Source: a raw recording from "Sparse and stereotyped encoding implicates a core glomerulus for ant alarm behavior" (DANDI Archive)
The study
The authors image odour-evoked calcium signals in the antennal lobe, the brain's first smell centre, of living clonal raider ants (Ooceraea biroi). They ask how alarm pheromones are represented across its glomeruli and how alike this is between individuals. Ants received alarm pheromones, general odorants or paraffin oil.

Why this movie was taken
It is one recording of many, a negative control with paraffin oil alone, from an ant in the general odorant experiment; it was not chosen for what it shows. The worker is 55 days into adulthood and expresses GCaMP6s in olfactory sensory neurons (ObirOrco-QF2, 15xQUAS-GCaMP6s); their axons in the right antennal lobe brighten as calcium rises. Two-photon imaging, 0.83 volumes per second: 40 frames, about 1.2 s apart, 0 to 47.18 s. Oil was given from 2.3 to 7.3 s. Left: fluorescence, dim planes brightened. Right: rise over the first two volumes, black 0% or less, white +150%; falls are not shown. Both are maximum projections of 8 of 33 planes (35-140 µm deep, 15 µm apart), so depth is lost. Sideways movement was corrected; movement or depth drift can still cause speckle, patches or bright edges at right. Bleaching was not corrected. Pixels are 0.385 µm. Up is lateral and right anterior, but the picture may be rotated or mirrored.

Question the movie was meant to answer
Does fluorescence in the antennal lobe change when paraffin oil alone is given, and if so, where and when?

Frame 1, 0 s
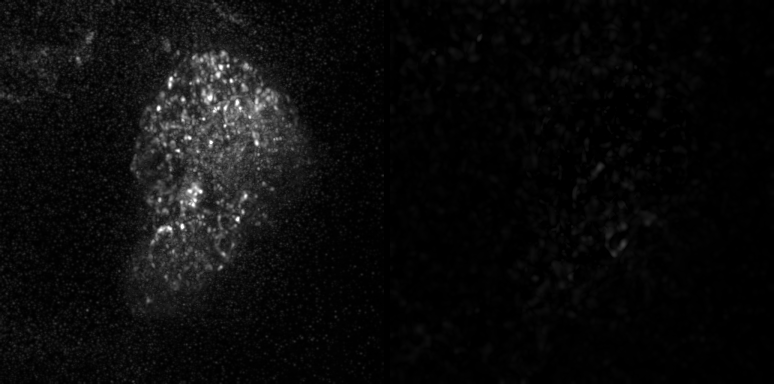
The right antennal lobe of this living ant is at rest, before any stimulus. Olfactory sensory neurons in the antenna send their axons here. In insects generally, axons from neurons carrying the same receptor converge on one glomerulus, where they synapse onto projection neurons and local interneurons. Clonal raider ants have roughly 500 glomeruli. When an odorant opens the receptor-Orco channels, the neurons fire, calcium enters their axon terminals, and GCaMP6s brightens. Only these input axons are labelled, so the downstream neurons stay invisible.

The experiment will deliver paraffin oil, the odour solvent, from 2.3 s. A response would point to the oil's own vapour, a contaminant or the airflow rather than to an added odorant.

For now, the labelled axons fill a compact lobe with a granular glow and scattered bright puncta, probably dense clusters of terminals or varicosities. This brightness mixes indicator abundance, depth and resting calcium, so a bright spot is not necessarily an active glomerulus. The rise map is nearly black, as it must be when this volume is part of its own baseline. Its faint flecks and short streaks form no glomerulus-shaped patch and most likely reflect noise or slight tissue movement.

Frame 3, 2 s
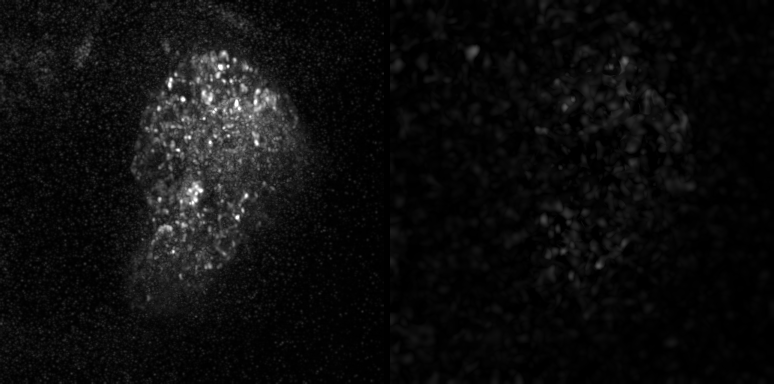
The olfactory sensory axons show no clear odour-type response as the oil pulse begins. This volume falls at about 2.4 s, almost at the 2.3 s onset, so vapour has had little time to reach the antenna and drive spikes and axonal calcium. A real response would probably fill one or more glomeruli and persist into later volumes.

Instead, weak rises are scattered as fine grains across the lobe and beyond its edge. Some increase is expected because this is the first volume outside its own two-volume baseline. The tissue has probably also shifted slightly in depth: the curved, labelled processes in the lobe's narrow end, distinct in both baseline volumes, have partly faded, while small rises appear among and beside them. A faint structure outside the lobe has changed shape too. The main bright puncta stay in place, so any shift is small, and weak spontaneous activity cannot be excluded.

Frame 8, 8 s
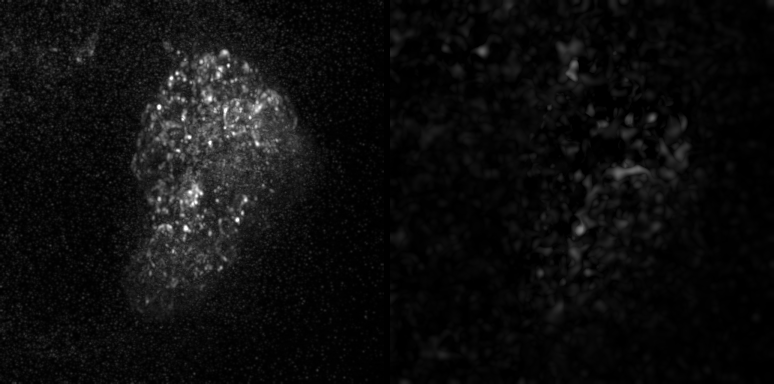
The olfactory sensory axons pass through the whole oil pulse, which ended at 7.3 s, without a broad or sustained glomerular response. Two small rises do fall inside it. A bead about 3 µm across, lateral to the central cluster of puncta, brightens by about 60% at 5 s and is gone by 6 s, which is brief for the slow indicator GCaMP6s. A rounded rise of about 50%, anterior to the cluster, holds through 6 and 7 s and is gone by 8 s. Each could be a weak response to oil or airflow, spontaneous firing, or a varicosity passing through a sampled plane. In another recording of this ant, 3-hexanone instead brightened much of the lobe from about 5 s and kept rising after the pulse.

A thin curved streak appears at about 7 s, just lateral to the rounded rise, and is still there at 8 s. It is narrow and edge-like, and as it persists the labelled structure also changes: several bright puncta at the lateral end dim while a two-lobed rise appears there, and new curved outlines appear at the anterior shoulder. A small change in depth, perhaps from the living ant's own body movement, would explain these together. Calcium entry into a few axons remains possible.

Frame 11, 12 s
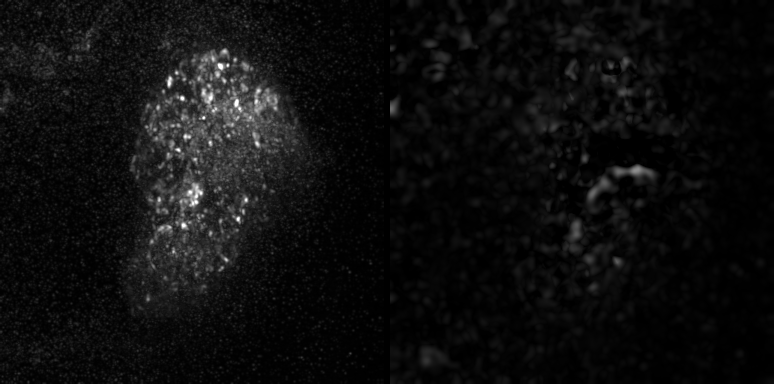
The olfactory sensory axons still show no sustained compact response nearly 5 s after the oil ended, although an odour response could now be strong: in another recording of this ant, 3-hexanone signals climbed until about 15 s. The streak becomes a more continuous hook by 12 s, bending posteriorly and medially. Beyond its medial end a group of small beads flashes at 8 s, reaches about 125% at 11 s, the strongest rise so far, and falls to less than half of that by 12 s. This could be a short burst of calcium in a few terminals, but such flicker fits tissue moving in depth at least as well.

The hook keeps its position. It follows a border in the dim, diffuse part of the lobe, and the strip just lateral to it not only lacks a rise but has dimmed by about 12% since 0-2 s. That fits a glomerular or neuropil edge that has slid slightly, brightening one side and dimming the other. The lobe does seem to shift: around 10 s the lateral puncta change and the central cluster dims, then both largely return.

Because the hook outlasts that brief shift, any displacement behind it must be more lasting, probably slow drift. Sustained calcium in a narrow axon bundle or the rim of a glomerulus is still possible.

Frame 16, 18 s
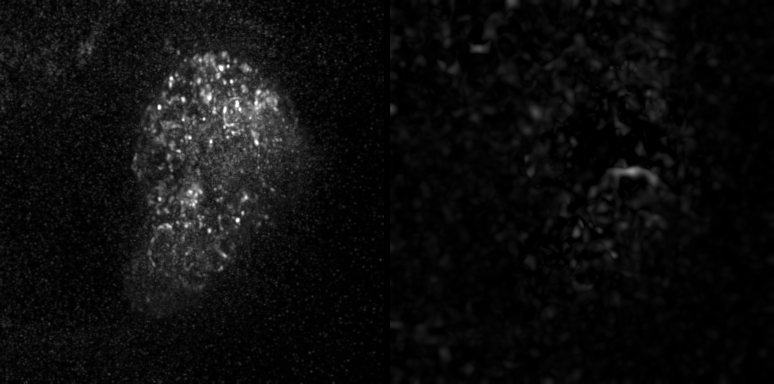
The olfactory sensory axons still give no convincing response to the oil, now more than 10 s after it ended. The hook weakens and breaks up between 13 and 17 s, then re-forms as a crisp arch at 18 s in nearly the same place. As it returns, the central cluster of puncta dims, much as it did near 10 s, and small curved outlines stand out among the puncta of the anterior shoulder. This weakens my earlier reading of slow drift: the neuropil more likely shifts back and forth, perhaps as the ant moves, carrying a glomerular border in and out of the sampled planes. The rounded rise seen medial to the hook during the oil also returns for one volume at 17 s, long after the oil, which makes it less likely to have been an oil response. Intermittent firing in a few axons remains possible.

A pair of small, rounded rises near the lobe's posterior margin is more activity-like in shape. They emerge faintly from about 10 s, are clear from 13 to 17 s at about 50%, and are only somewhat weaker at 18 s. They lie in a dim region where slight shifts produce large fractional changes, and their onset is later than that of the 3-hexanone signals in this ant, already rising by 5 s. Slow movement or spontaneous calcium therefore seems likelier than an oil response.

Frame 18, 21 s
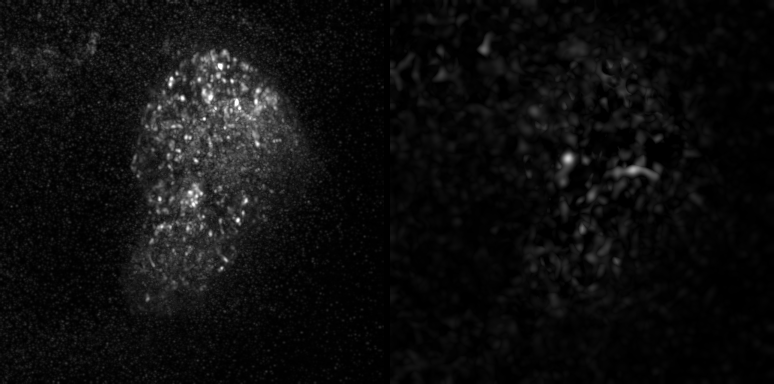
The olfactory sensory axons produce a new compact rise, but more than 13 s after the oil ended. Lateral to the central cluster of puncta, a faint elongated patch appears at 19 s where there was almost nothing at 18 s, then becomes a rounded spot of about 120%, some 4 µm across, with a dimmer tail running medially, by 21 s. Its shape and two-volume build-up would fit calcium entering a small group of terminals, probably from spontaneous firing, since a direct oil response should have started much earlier. The bead that flashed during the oil, about 7 µm anterior to this spot, also returns at 21 s, so its first flash was not tied to the oil alone.

Movement is a strong rival, because the lobe shifts again in the same interval: the central cluster brightens slightly, the curved processes in the narrow medial end fade, and tissue outside the lobe also shows new rises. A varicosity sliding into a sampled plane could look the same. The hook stays in place, shortening at 19 s and lengthening at 21 s, which still fits a border moving back and forth.

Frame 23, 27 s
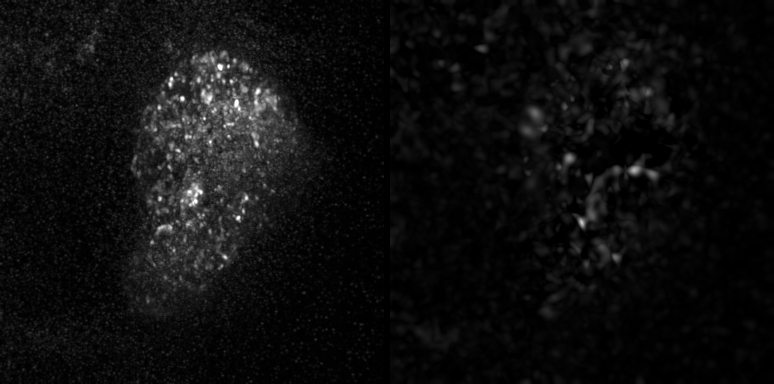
The olfactory sensory axons still show no response tied to the oil, nearly 20 s after it ended. The compact spot lateral to the central cluster does not flare and decay like a single brief calcium event: it dims by 22 s, then remains, with a variable medial tail, through 27 s. Repeated firing could sustain it, but this persistence weakens my earlier preference for spontaneous activity and makes a displaced varicosity at least as likely.

The hook lengthens by 23 s, shortens at 24 s, then extends medially by 27 s as a long arc. Its bright tip lies within a few micrometres of the beads that flashed at 11 s, so these probably belong to one small group of terminals or varicosities that lights up again. The neighbouring lateral zone shows little rise, and a curved process in the narrow end becomes more distinct, so the neuropil has probably shifted further.

The two rounded rises at the posterior margin, present since about 13 s, never fully disappeared and strengthen again from 22 s to about 60%. A signal that lasts this long fits slow spontaneous calcium or a lasting displacement better than a brief burst of firing.

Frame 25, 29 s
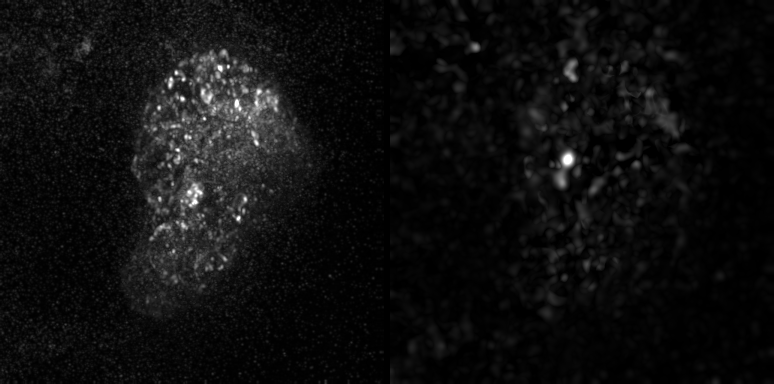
The olfactory sensory axons produce their strongest local rise so far, about 22 s after the oil ended, too late for a simple oil response. The compact spot lateral to the central cluster reaches the top of the rise scale at 28 s and enlarges by 29 s, and its medial tail becomes a distinct second lobe. This would fit calcium building in a small group of terminals, probably through spontaneous firing.

The neuropil moves at the same time, however. The hook thins at 28 s and is reduced to fragments by 29 s, while the dimmed zone beside it brightens and fills with weak grain, and the curved processes of the narrow medial end lose contrast. The loss of both halves of this border pattern supports the displaced-edge reading of the hook. The same shift could carry a bright varicosity further into a sampled plane, so calcium and movement remain hard to separate for the spot.

The posterior pair weakens but stays visible, as it has in every volume since about 13 s. Its slow course over some 16 s resembles neither a response locked to the oil pulse nor a brief burst of firing.

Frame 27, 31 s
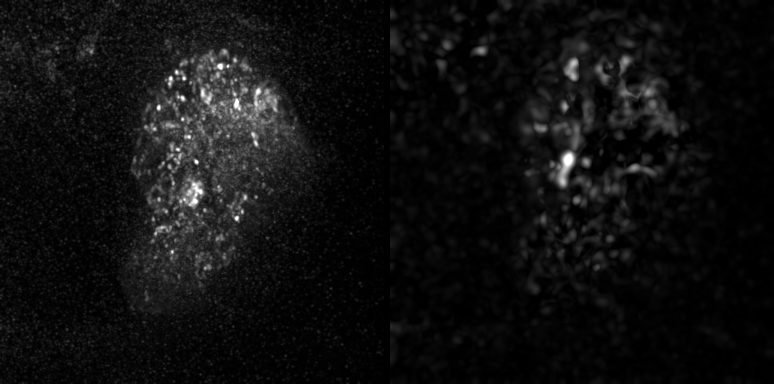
The olfactory sensory axons keep the compact rise lateral to the central cluster, about 24 s after the oil ended. The spot dims and narrows at 30 s, then by 31 s its medial lobe has brightened and joined it in a short continuous bar. Neighbouring terminals along one axon branch could look like this if repeated firing kept their calcium high. A bright process lying in a sampled plane would also give this shape.

The neuropil shifts again by 31 s, and more widely than before: the curved processes in the narrow medial end blur, the central cluster looks fuller, a two-lobed rise at the lateral end exceeds 100%, patchy rises with curved outlines spread across the anterior shoulder, and a short arch of the hook returns beside a rise-free zone. The medial lobe brightens in step with these distant changes, so movement probably explains it. Because the spot persists while the hook fades and returns, this movement alone does not explain the spot, though a more lasting displacement could.

A fleck just medial to the central cluster reaches the top of the scale at 30 s and is gone by 31 s. It sits where the hook's bright tip was at 27 s, so it is a recurrent signal, from a few terminals firing intermittently or a varicosity repeatedly crossing a sampled plane.

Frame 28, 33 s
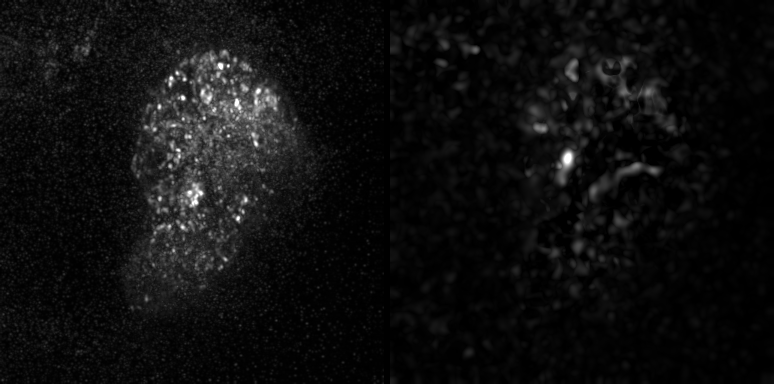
The olfactory sensory axons still show no rise tied to the oil, about 25 s after it ended. The compact rise lateral to the central cluster stays strong, but its medial lobe dims, so the short bar of 31 s becomes a spot with a fading tail. If both belonged to one firing axon branch, their calcium would probably fall together. The spot sits at the top of the rise scale, but its own fluorescence is not saturated and holds steady while the lobe loses about a fifth or less, so the two are probably separate structures. Ongoing firing and a displaced varicosity both remain possible for the spot itself.

The hook regrows from a short arch into a long arc reaching posteriorly and medially, again beside a zone with little rise, while patches across the anterior shoulder and medial lobe weaken. This joint change fits the neuropil shifting back toward a position like that at 27 s, carrying the same border into the sampled planes.

The posterior pair remains faintly visible, and a smaller, brighter rise just anterior to it barely changes.

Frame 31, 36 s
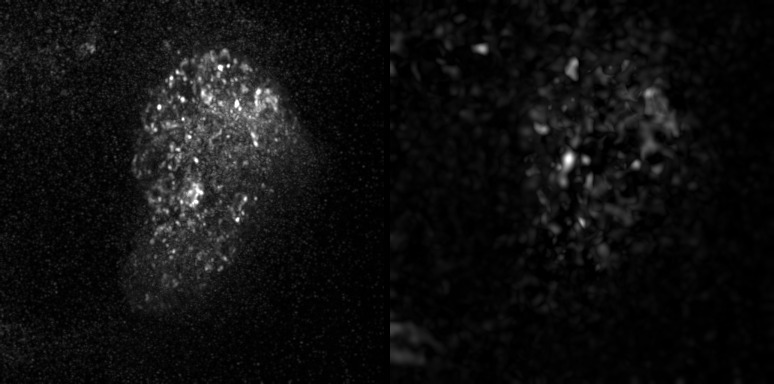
The olfactory sensory axons still show no rise tied to the oil, about 29 s after it ended; the main change looks like another shift of the neuropil. The hook loses its posterior-medial limb at 34 s, breaks up at 35 s and is gone by 36 s except for small beads. The strip beside it brightens and fills with weak grain, and patches strengthen along the anterior shoulder. Rises also appear outside the lobe, beyond its posterior-medial side. Such scattered changes fit movement in depth better than axons firing together, and repeat the hook's loss at 29 s.

The compact spot lateral to the central cluster outlasts this shift. It is weakest at 34 s, while the hook is still long, and recovers partly by 36 s as the hook breaks up, while its medial lobe becomes a distinct bead. Varying calcium in a few terminals or a partly displaced varicosity would both fit. The bead anterior to the spot, which first flashed during the oil and returned at 21-24 and 31 s, flickers again at 34 and 36 s; firing locked to the oil does not explain this repetition. The fleck medial to the cluster returns at 35-36 s where it stood at 27 and 30 s, so intermittent firing or repeated movement could explain it.

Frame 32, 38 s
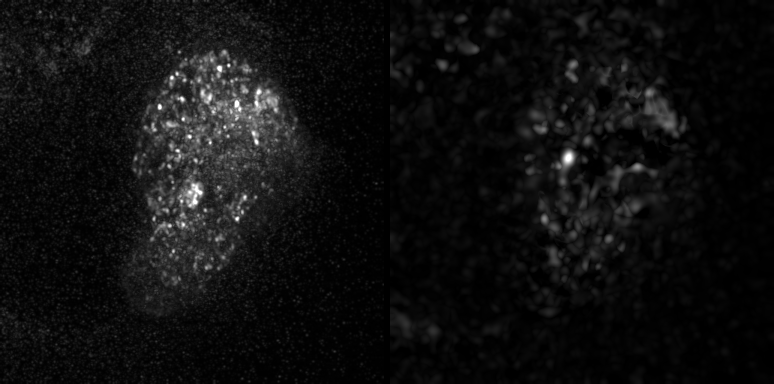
The olfactory sensory axons still show no rise tied to the oil, about 30 s after it ended, and the neuropil again seems to shift toward an earlier position. Within one volume the hook, gone at 36 s, re-forms as a short arch with a limb reaching posteriorly and medially, and the rise-free zone just lateral to it reopens. The central cluster also looks fuller. A border returning to nearly the same place this fast fits tissue moving back and forth better than axons firing again along the same line.

The compact spot lateral to the central cluster barely changes in strength and keeps its place, while its medial lobe dims. It does not follow the hook: it was weakest at 34 s with the hook long, recovered as the hook broke up, and holds steady now that the hook is back. At 29 s, too, it was strong while the hook was in fragments. The shift behind the hook therefore does not by itself account for the spot, and sustained calcium in a few terminals remains possible, as does a varicosity displaced independently of that border.

The bead anterior to the spot and the fleck medial to the cluster fade again, in keeping with their flickering so far.

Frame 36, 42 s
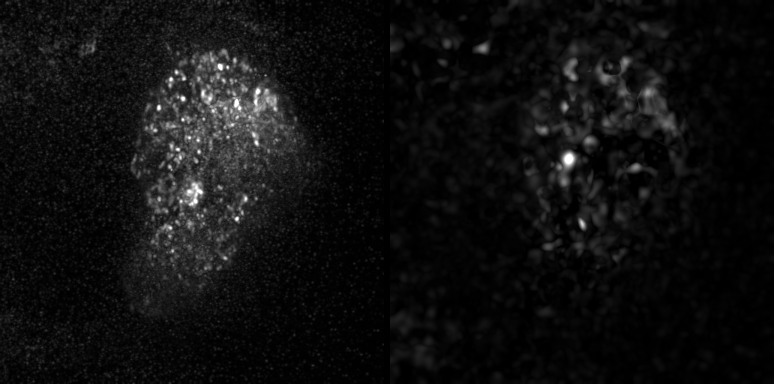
The olfactory sensory axons still show no rise tied to the oil, about 34 s after it ended. The compact spot lateral to the central cluster dips slightly around 39-40 s, then is bright and full again by 42 s, while its medial lobe fades and returns as a bead. This joint recovery fits one axon branch regaining calcium, or two varicosities moving back into a sampled plane.

The neuropil still seems to shift: the hook loses its posterior-medial limb and shrinks to a short arch by 42 s. At the lateral end, the ring of rises around a rise-free centre, already seen around 24 and 31 s, strengthens again from 40 to 42 s, as a bright punctum displaced from its baseline position might produce.

A rounded rise anterolateral to the spot, about 4 µm across, lasts from 38 to 42 s at up to 80%. It lies about 7 µm lateral to the flickering bead and is a separate site, so it does not make that bead's activity sustained. Lasting several volumes, it could be calcium in a few terminals, though a displaced varicosity would look the same. The fleck medial to the cluster appears at 40 s, vanishes, and returns at 42 s in the same place, so intermittent firing or repeated movement could explain it.

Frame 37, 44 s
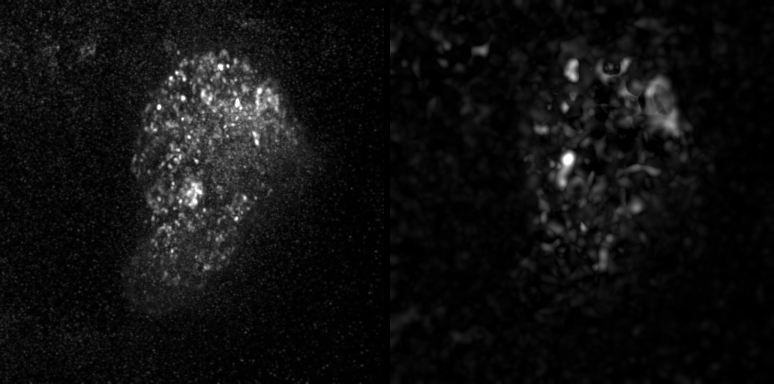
The olfactory sensory axons still show no rise tied to the oil, about 36 s after it ended. The compact spot lateral to the central cluster stays at the top of the rise scale, while its medial lobe brightens and joins it in a continuous bar, much as at 31 s. As then, this coincides with changes across the whole lobe: the central cluster is at its fullest and the two-lobed rise at the lateral end again exceeds 100%. A bright process carried into a sampled plane therefore explains the lobe better than renewed firing along one branch.

On the anterior shoulder, patchy rises gather into a broader rounded patch, perhaps the size of a glomerulus, with a brighter rim and a dimmer middle. A driven glomerulus would probably fill more evenly, so a displaced glomerular border seems likelier, though spontaneous calcium is possible.

Other changes also suggest movement: the hook flattens into a thin arch, and the rounded rise medial to it, the one first seen during the oil, strengthens to about 75%. Its return so late shows that it does not need the oil. The anterolateral rise of 38-42 s fades sharply, while the fleck medial to the cluster dims but stays visible.

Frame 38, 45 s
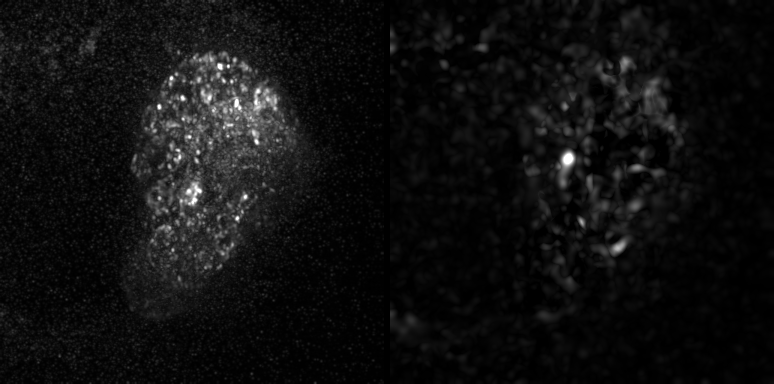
The olfactory sensory axons still show no rise tied to the oil, about 38 s after it ended. The compact spot lateral to the central cluster keeps its place, while its medial lobe dims again to a faint tail, as it did at 33 s. The spot is at the top of the rise scale, but its unsaturated fluorescence increases slightly as the lobe falls. Firing shared along one branch would not do this, so the two are probably separate structures, one changing with the lobe-wide shifts and the other largely not.

The rounded patch on the anterior shoulder weakens and breaks into thin streaks within one volume. It neither filled in nor decayed evenly, which supports the displaced-border reading over a driven glomerulus. The two-lobed rise at the lateral end almost disappears at the same time, and weak grain spreads beyond the lobe, so the tissue has probably shifted again.

A short, oblique rise of about 110% appears at the anteromedial margin, close to a labelled process where weaker rises came and went at about 6, 10, 19 and 40 s. Its edge position and recurrence favour movement, though a brief calcium rise in a few axons cannot be excluded. The fleck medial to the cluster is still present, now for a third volume.

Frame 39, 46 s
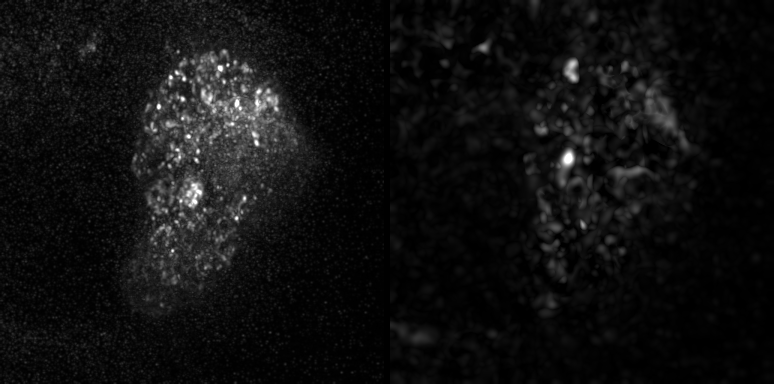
The olfactory sensory axons still show no rise tied to the oil, about 39 s after it ended, and the neuropil seems to shift once more. The oblique rise at the anteromedial margin vanishes within one volume, as the two-lobed rise at the lateral end returns to about 120%. That rise has come and gone in the same place since 8 s, notably at 31, 36 and 44 s, usually with other lobe-wide changes, so it is probably a labelled structure moving into a sampled plane rather than a new calcium event. The hook, broken at 45 s, becomes a continuous arch, and a diffuse patch spreads along the anterior shoulder. A curved rim of weak rises also forms around the central cluster, whose middle shows little rise although the cluster looks fuller. Such an outline fits bright terminals moving relative to their baseline position better than the terminals filling with calcium together.

The compact spot lateral to the cluster keeps its place, but its core dims slightly and its medial tail stays dim. Slightly falling calcium or a partly displaced varicosity would fit. The fleck medial to the cluster persists through a fourth volume, longer than any of its earlier appearances, so lasting calcium in a few terminals or a lasting displacement is now likelier there than a brief flicker.

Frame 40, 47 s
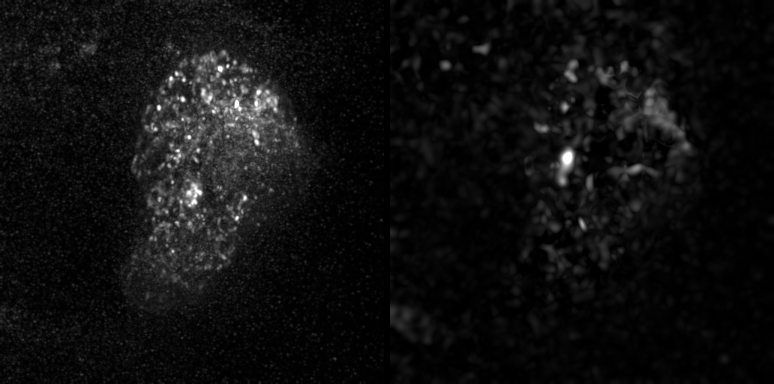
The olfactory sensory axons reach the end of the recording, about 40 s after the oil ended, with no sustained rise tied to it. The neuropil appears to shift again: the curved rim around the central cluster disappears, weak rises across the medial lobe fade, and the two-lobed lateral rise dims. The compact spot lateral to the cluster keeps its place at the top of the rise scale, and its fluorescence holds or falls slightly while its medial lobe brightens into a bead. The two again change independently, which argues against calcium shared along one axon branch. The fleck medial to the cluster is still present, as in every volume since 42 s.

The hook remains a thin arch, and the anterior-shoulder patch persists, uneven and streaked rather than filled like a driven glomerulus.

Overall, fluorescence changed locally and mostly late. During the oil pulse only two small rises stood out, the bead at 5 s and the rounded rise at 6-7 s, and both returned long after the oil had stopped, so neither is good evidence of an oil response. Movement probably explains much of the rest, with spontaneous calcium possible at the spot. Glomeruli between the displayed planes remain untested here, and falls in calcium were not mapped.

